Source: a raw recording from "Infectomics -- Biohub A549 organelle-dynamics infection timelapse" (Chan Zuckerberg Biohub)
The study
The archive collects live 3D timelapses of A549 human lung adenocarcinoma cells carrying fluorescent organelle reporters, on a combined label-free and light-sheet microscope, in uninfected, Zika-infected and dengue-infected conditions. With this marker, 12 uninfected and 12 dengue fields were filmed.

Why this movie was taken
It is one of many fields recorded to follow organelles and infection together; it was not chosen for what it shows and may be uneventful. Cells received dengue virus at MOI 5. Top panel: green, TOMM20 (mitochondria); magenta, mCherry viral infection sensor. From general knowledge, not the record, such sensors are anchored in the endoplasmic reticulum and move into the nucleus once the viral protease cuts them. Bottom panel: label-free phase of the same field, one plane. There are 33 frames, 28.3 min apart, from 3.5 to 18.58 h after infection (taking the archive's time as that of the first frame); 0.178 µm per pixel. Fluorescence is a projection that may not span the whole cell depth, shown with gamma 0.7 and fixed contrast; the brightest parts can saturate. Bleaching, drift and focus are uncorrected. Fields of one well may overlap.

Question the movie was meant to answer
Do the sensor's distribution, the mitochondria and cell shape change during this period after dengue virus is added, and if so when and in which cells?

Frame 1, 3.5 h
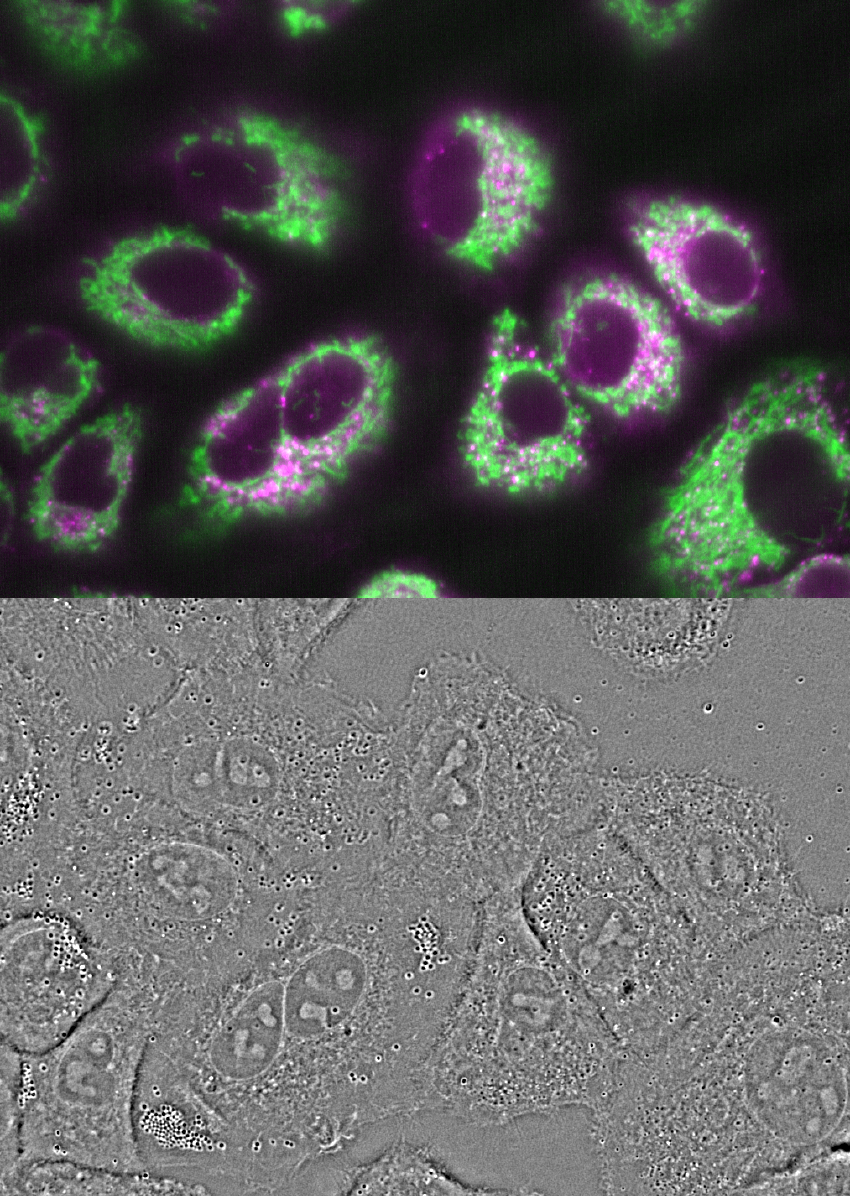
These A549 lung epithelial cells are early in a possible dengue infection, and no cell yet shows a clear switch of the sensor into the nucleus. Dengue enters by endocytosis, and its RNA is translated at the ER into a polyprotein that the viral NS2B-NS3 protease helps cut. If the sensor works as such reporters generally do, that protease would free mCherry from the ER to enter the nucleus, so nuclear signal would report viral translation rather than entry.

At 3.5 h the sensor lies mostly around the nucleus, as a haze and bright puncta among the mitochondria. The puncta are perhaps lysosomes, where mCherry survives degradation. Most nuclei carry a weak signal, varying between cells, so a real switch must be judged as a rise within each cell. At MOI 5 most cells should have met virus, but nothing here identifies which are infected.

TOMM20, on the outer mitochondrial membrane, shows dense perinuclear networks, massed on one side of some nuclei. They look threadlike in the large cell at the right edge and more granular in several neighbours. Phase shows mostly spread cells with intact nuclei and distinct nucleoli, one apparently binucleate, and clusters of refractile droplets, probably lipid. There is no obvious widespread cell damage.

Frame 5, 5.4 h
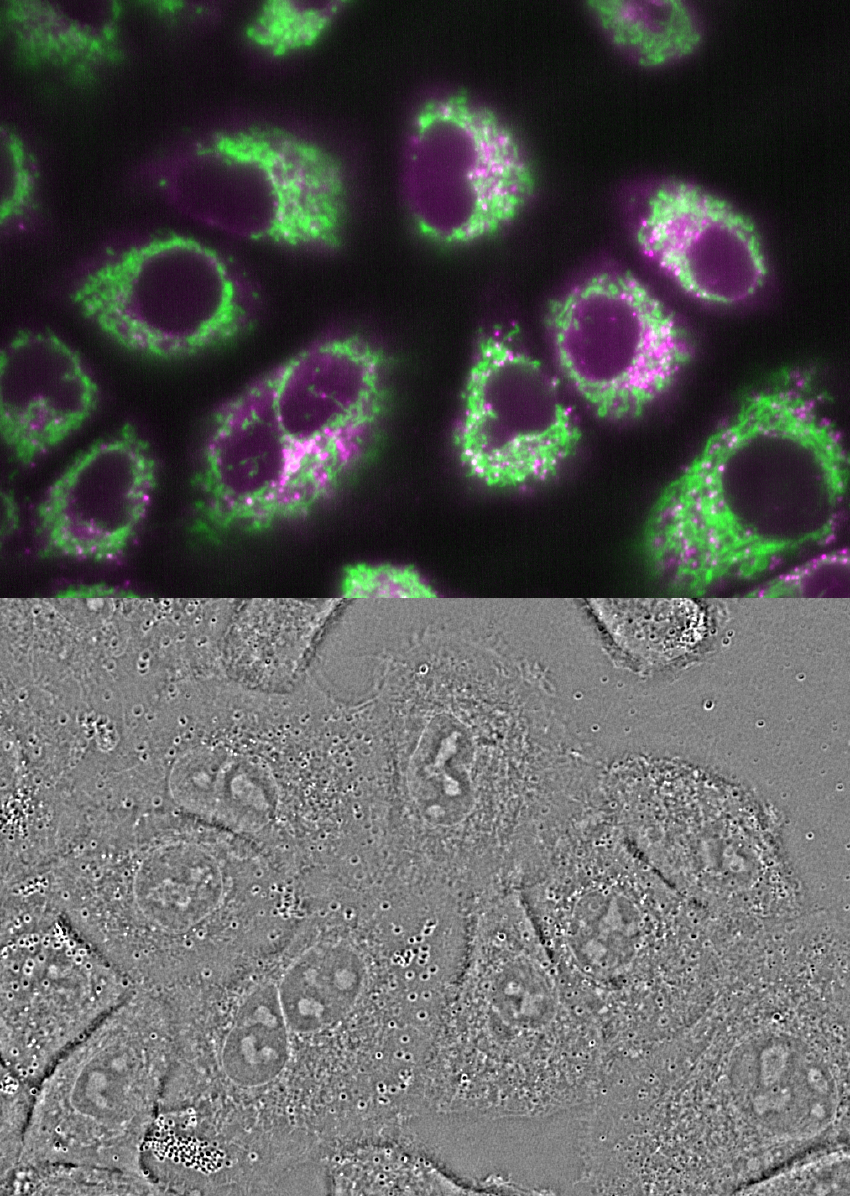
The cells keep rearranging their organelles and edges, but none switches the sensor into its nucleus. By 5.4 h mCherry is still mainly perinuclear haze and puncta, and differences in nuclear signal are no larger than the flicker between frames. If infection is under way, viral protease has probably not yet cut enough sensor to show. In other dengue infections, viral protein generally accumulates later than this, so the silence does not mean the cells are uninfected.

Mitochondria remain networked, with no general fragmentation or collapse. In the upper central cell the one-sided TOMM20 mass extends further around both ends of the nucleus, while the sensor puncta shift among the mitochondria, as expected of microtubule-based transport. Threads are clear in the large right-hand cell and the apparently binucleate cell, which argues against early mitochondrial damage.

In phase, the rounded cell at the left edge becomes more angular and the compact droplet cluster beside the binucleate pair of nuclei disperses. Ordinary motility and traffic explain these changes without invoking dengue.

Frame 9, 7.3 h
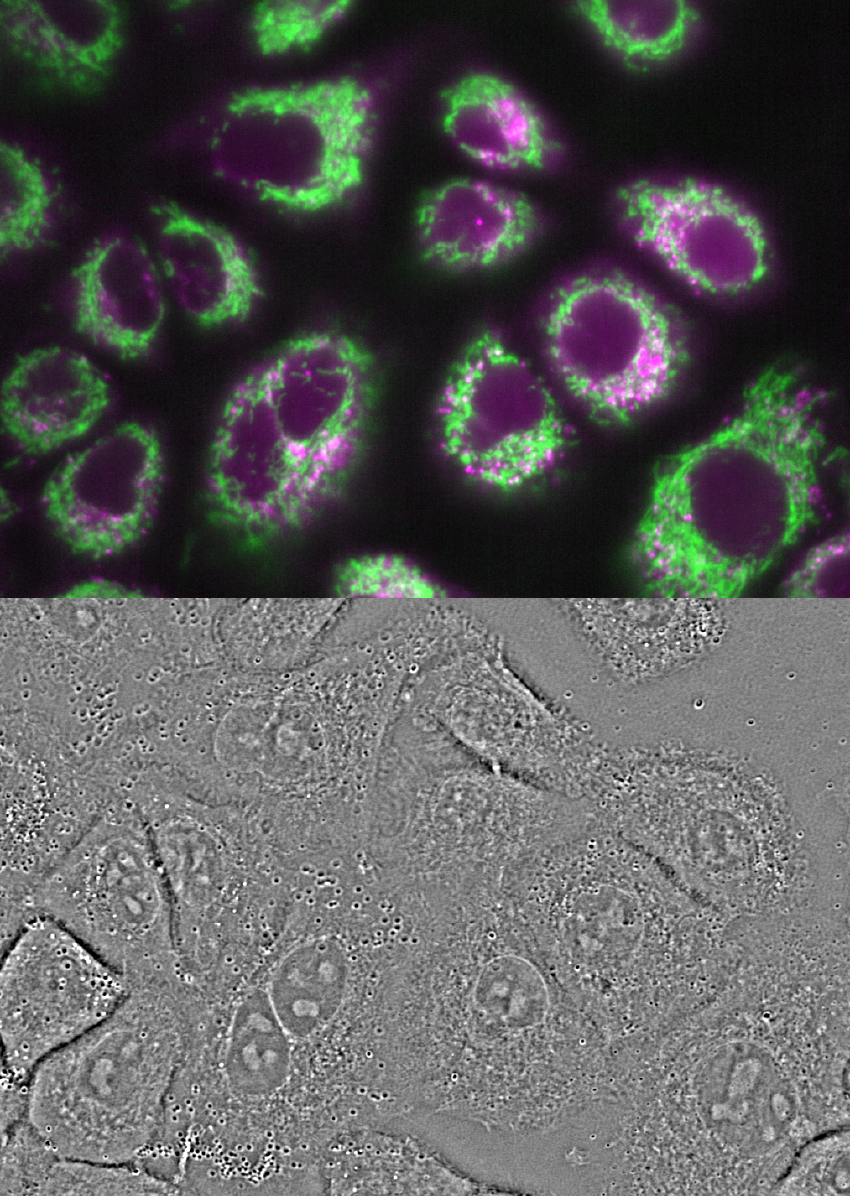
Two cells complete mitosis, so exposure to dengue has not stopped either from dividing. The left-central cell loses its distinct nucleoli by 5.9 h, when sensor signal gathers on opposite sides of its nucleus, probably around separating centrosomes. It is round at 6.3 h and two cells at 6.8 h. The upper central cell follows about half an hour later: it is round with a chromosome plate at 6.8 h, and its two daughters are flattening by 7.3 h.

At the plate stage, TOMM20 breaks into short pieces around the cell and bright mCherry clusters lie on either side of the chromosomes, probably vesicles at the spindle poles. In other cells, CDK1 drives such mitochondrial fission through Drp1, helping both daughters inherit mitochondria, so this is not evidence of viral damage.

Some non-dividing cells also begin a small but sustained nuclear rise from about 6 h. Since 5.4 h nuclear mCherry has gained roughly 1.4-fold in the upper-right cell and in the cell below the upper central daughters, and more in the large, initially dim right-hand cell, while the round cell between them barely changes. The first two nuclei now just match their surrounding ER haze, which probably marks the first cleaved sensor. Interphase mitochondria stay networked.

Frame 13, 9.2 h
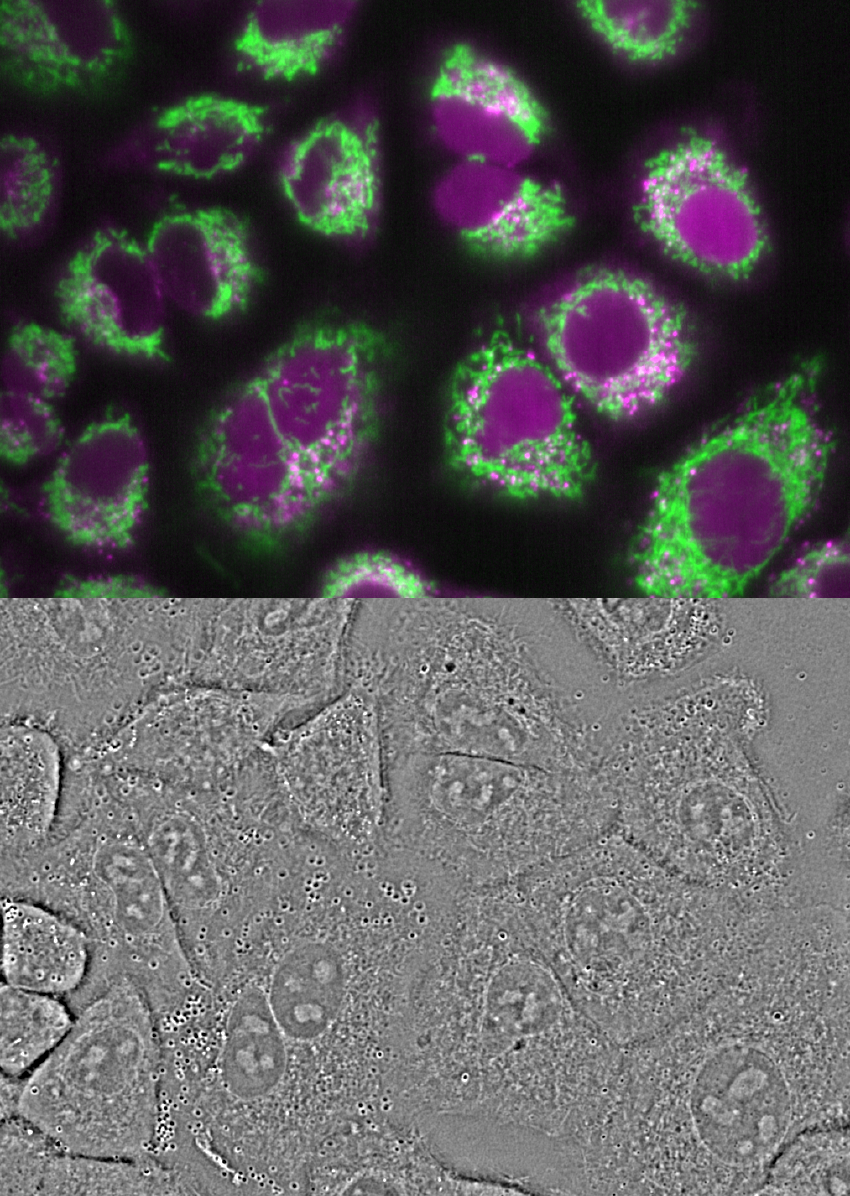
Nuclear switching of the sensor becomes obvious in several cells, the clearest sign so far of dengue protease activity. Since 5.4 h nuclear mCherry has risen about 2.5-fold in both the non-dividing upper-right cell and the cell below the upper central daughters, and about threefold in the large right-hand cell from a dim start. In the first two, the nucleus now outshines the surrounding ER haze. A similar ER-anchored reporter began entering nuclei about 8 h after dengue infection, and not in mock-infected cells (PMC9640912).

In the upper central daughters mCherry fills both nuclei by about 8.2 h and keeps rising. Mitosis alone is a poor explanation, because the left-central daughters divided about as recently and remain dim; daughters in uninfected wells also keep dark nuclei. The sisters probably inherited one infection along with the cytoplasm. The binucleate cell gains less, about 1.7-fold, and the round cell least, as expected if infections advance at different rates.

Mitochondria stay networked in the switching cells, with no collapse. Division continues: the left-edge cell rounds at 7.7 h and is two by 8.2 h, and the cell left of the bright daughters is cleaving at 8.7 h, its daughters spreading by 9.2 h.

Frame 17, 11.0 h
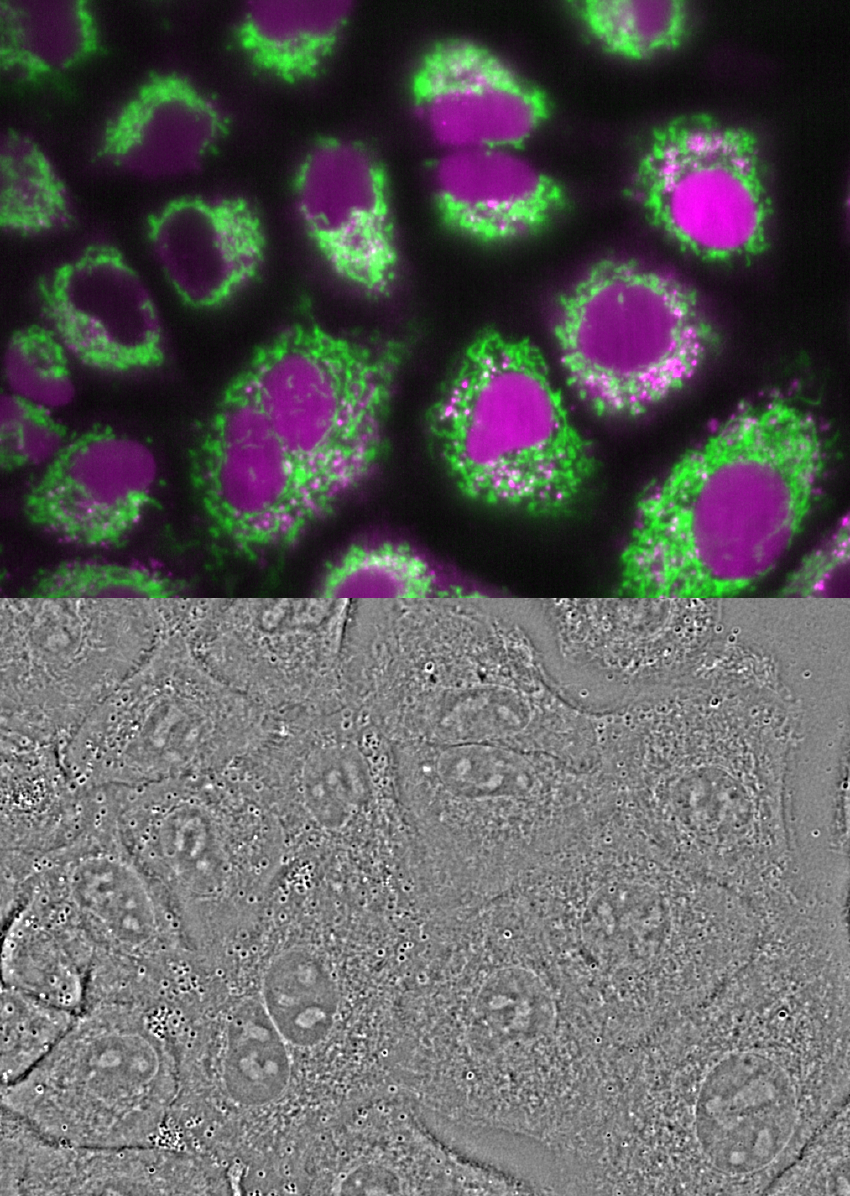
Viral protease activity probably now advances through most of the field. The upper-right cell, the cell below the upper central daughters, the large right-hand cell and the cell at lower left each roughly double their nuclear mCherry between 9.2 and 11.0 h, and the binucleate cell gains about 1.7-fold. The upper-right nucleus is nearly saturated by 11.0 h. The upper central daughters and the round cell rise about 1.4-fold, and the left-edge daughters now have mCherry-filled nuclei too. Only the left-central sisters stay clearly darker in the nucleus than in the cytoplasm.

Cytoplasmic haze fades as the nucleus fills: in the upper-right cell it falls by about a third. This argues that ER-anchored sensor is being cut and moved, not simply made in greater amounts. Bright perinuclear puncta persist, as they would if they hold sensor that the protease cannot reach, probably in lysosomes.

TOMM20 still forms networks, with distinct threads in the cell below the upper central daughters, whose nucleus is indented beside a mitochondria-rich area. Nucleoli and cell spreading persist, so sensor cleavage precedes any obvious organelle damage. The left-edge daughters begin to flatten, while the later-dividing pair spreads further.

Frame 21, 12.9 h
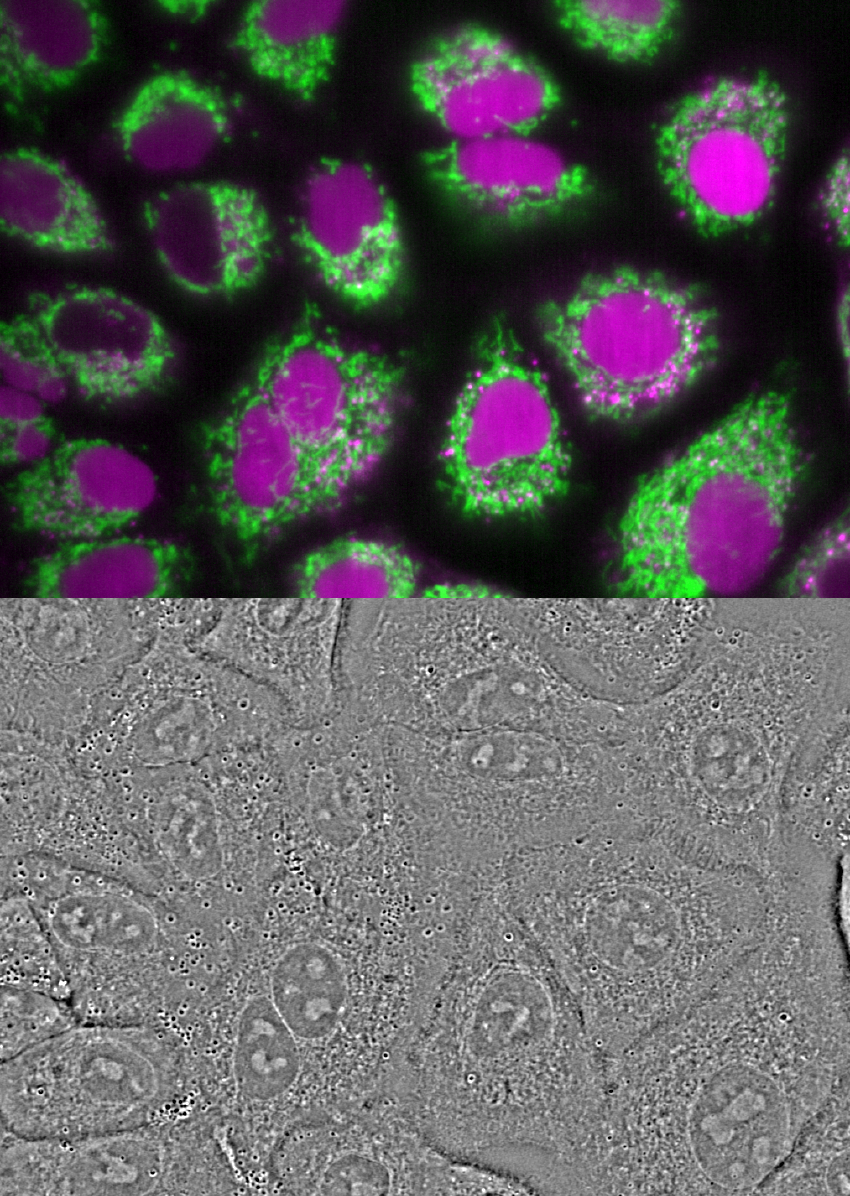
Probable viral protease activity keeps advancing on separate clocks. The round cell, a slow starter whose nucleus overtook its cytoplasmic haze only at about 10.6–11 h, now accelerates: nuclear mCherry rises about 1.8-fold from 11.0 to 12.9 h while its haze falls by about 40%, without division. The upper central daughters climb about 1.5-fold, as does the right-hand cell of the pair born at 8.7 h; its sister stays about half as bright. The binucleate cell brightens in both nuclei, as expected if they share one cytoplasmic pool of cut sensor.

The earliest cells slow down instead. The indented nucleus gains almost nothing and the upper-right nucleus holds steady just below saturation. Their ER haze is by now much reduced, so the uncut sensor pool is probably running low rather than the protease failing. The left-central sisters remain dim: uninfected, slower, or expressing little sensor.

Mitochondria draw closer around the indented nucleus, with threads reaching into one tapered end, and thin to a narrow band in the lower upper-central daughter. These probably reflect cell-shape changes; TOMM20 networks and nucleoli persist, so no general damage accompanies the switch.

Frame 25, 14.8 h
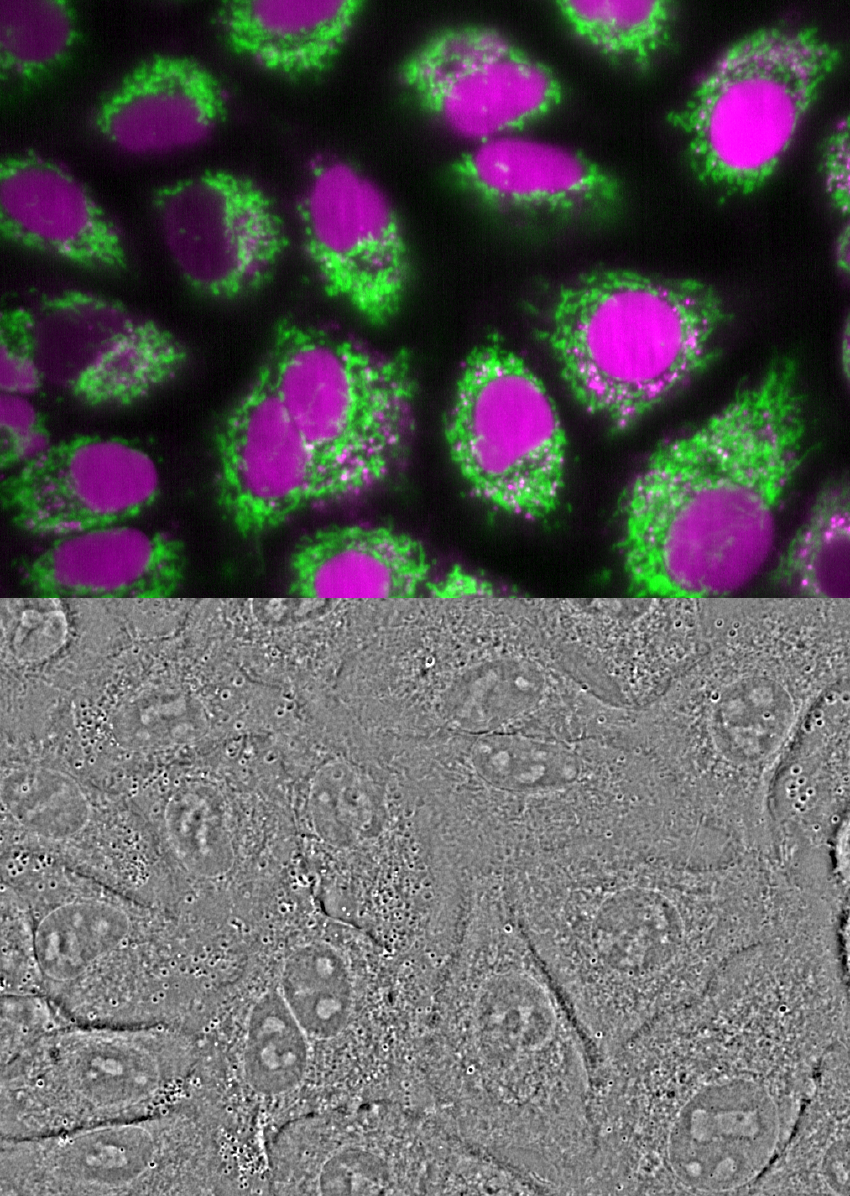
Probable viral protease activity continues to build, most clearly in the round cell, whose nuclear mCherry climbs through every frame and approaches saturation by 14.8 h. Both upper central daughters gain a little more, the cell to their left gains nearly 1.5-fold, its dimmer sister about 1.7-fold, and a left-edge cell that was dim at 12.9 h brightens. The indented nucleus rises modestly from about 13.9 h, while the large right-hand cell gains little. In the left-central sisters the nucleus, until now darker than the cytoplasm, draws level with it, which may be the very start of a late switch.

The strongest cells keep distinct mitochondrial networks: the round cell extends threads at 13.9–14.3 h, then draws them in slightly. The indented-nucleus cell loses its mitochondria-filled taper and becomes more compact. A dim left-central cell also gathers its mitochondria to one side before any strong switch, and one-sided mitochondria are common in uninfected wells, so such redistribution does not track sensor cleavage and probably reflects motility. Nucleoli and attachment persist, with no obvious cell death.

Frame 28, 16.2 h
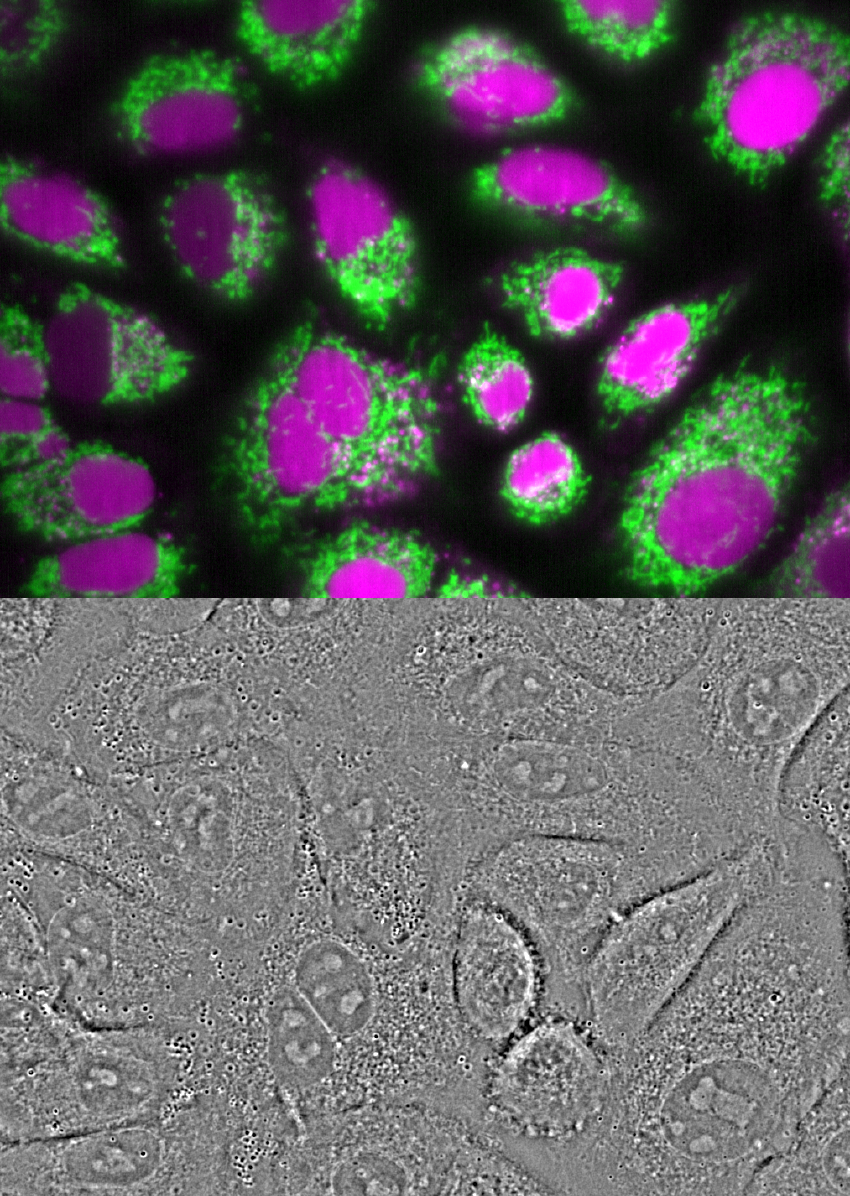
Two of the cells with the strongest sensor signal divide, so substantial probable protease activity has not blocked their cell cycle. The indented-nucleus cell is round with condensed chromosomes by 15.3 h and two daughters by 15.8 h. The round cell is still spread at 15.3 h but cleaving by 15.8 h.

As each nuclear envelope opens, nuclear mCherry spreads through the cytoplasm, showing that the released sensor is soluble rather than envelope-bound. All four small daughter nuclei are bright by 16.2 h, within about one frame. In the indented-nucleus pair, the two nuclei together hold about as much mCherry as their mother's nucleus did at 14.8 h, in slightly less area. That fits re-import of sensor cut before division and needs no burst of protease.

The left-central sisters finally switch: their nuclei, level with the cytoplasm at 14.8 h, are about twice as bright as it by 16.2 h. They were late rather than untouched.

TOMM20 breaks into short pieces during division, then masses around the daughter nuclei. The later-dividing pair is already spreading, while the other pair stays rounded with ruffled or blebbed edges, which is common after cytokinesis.

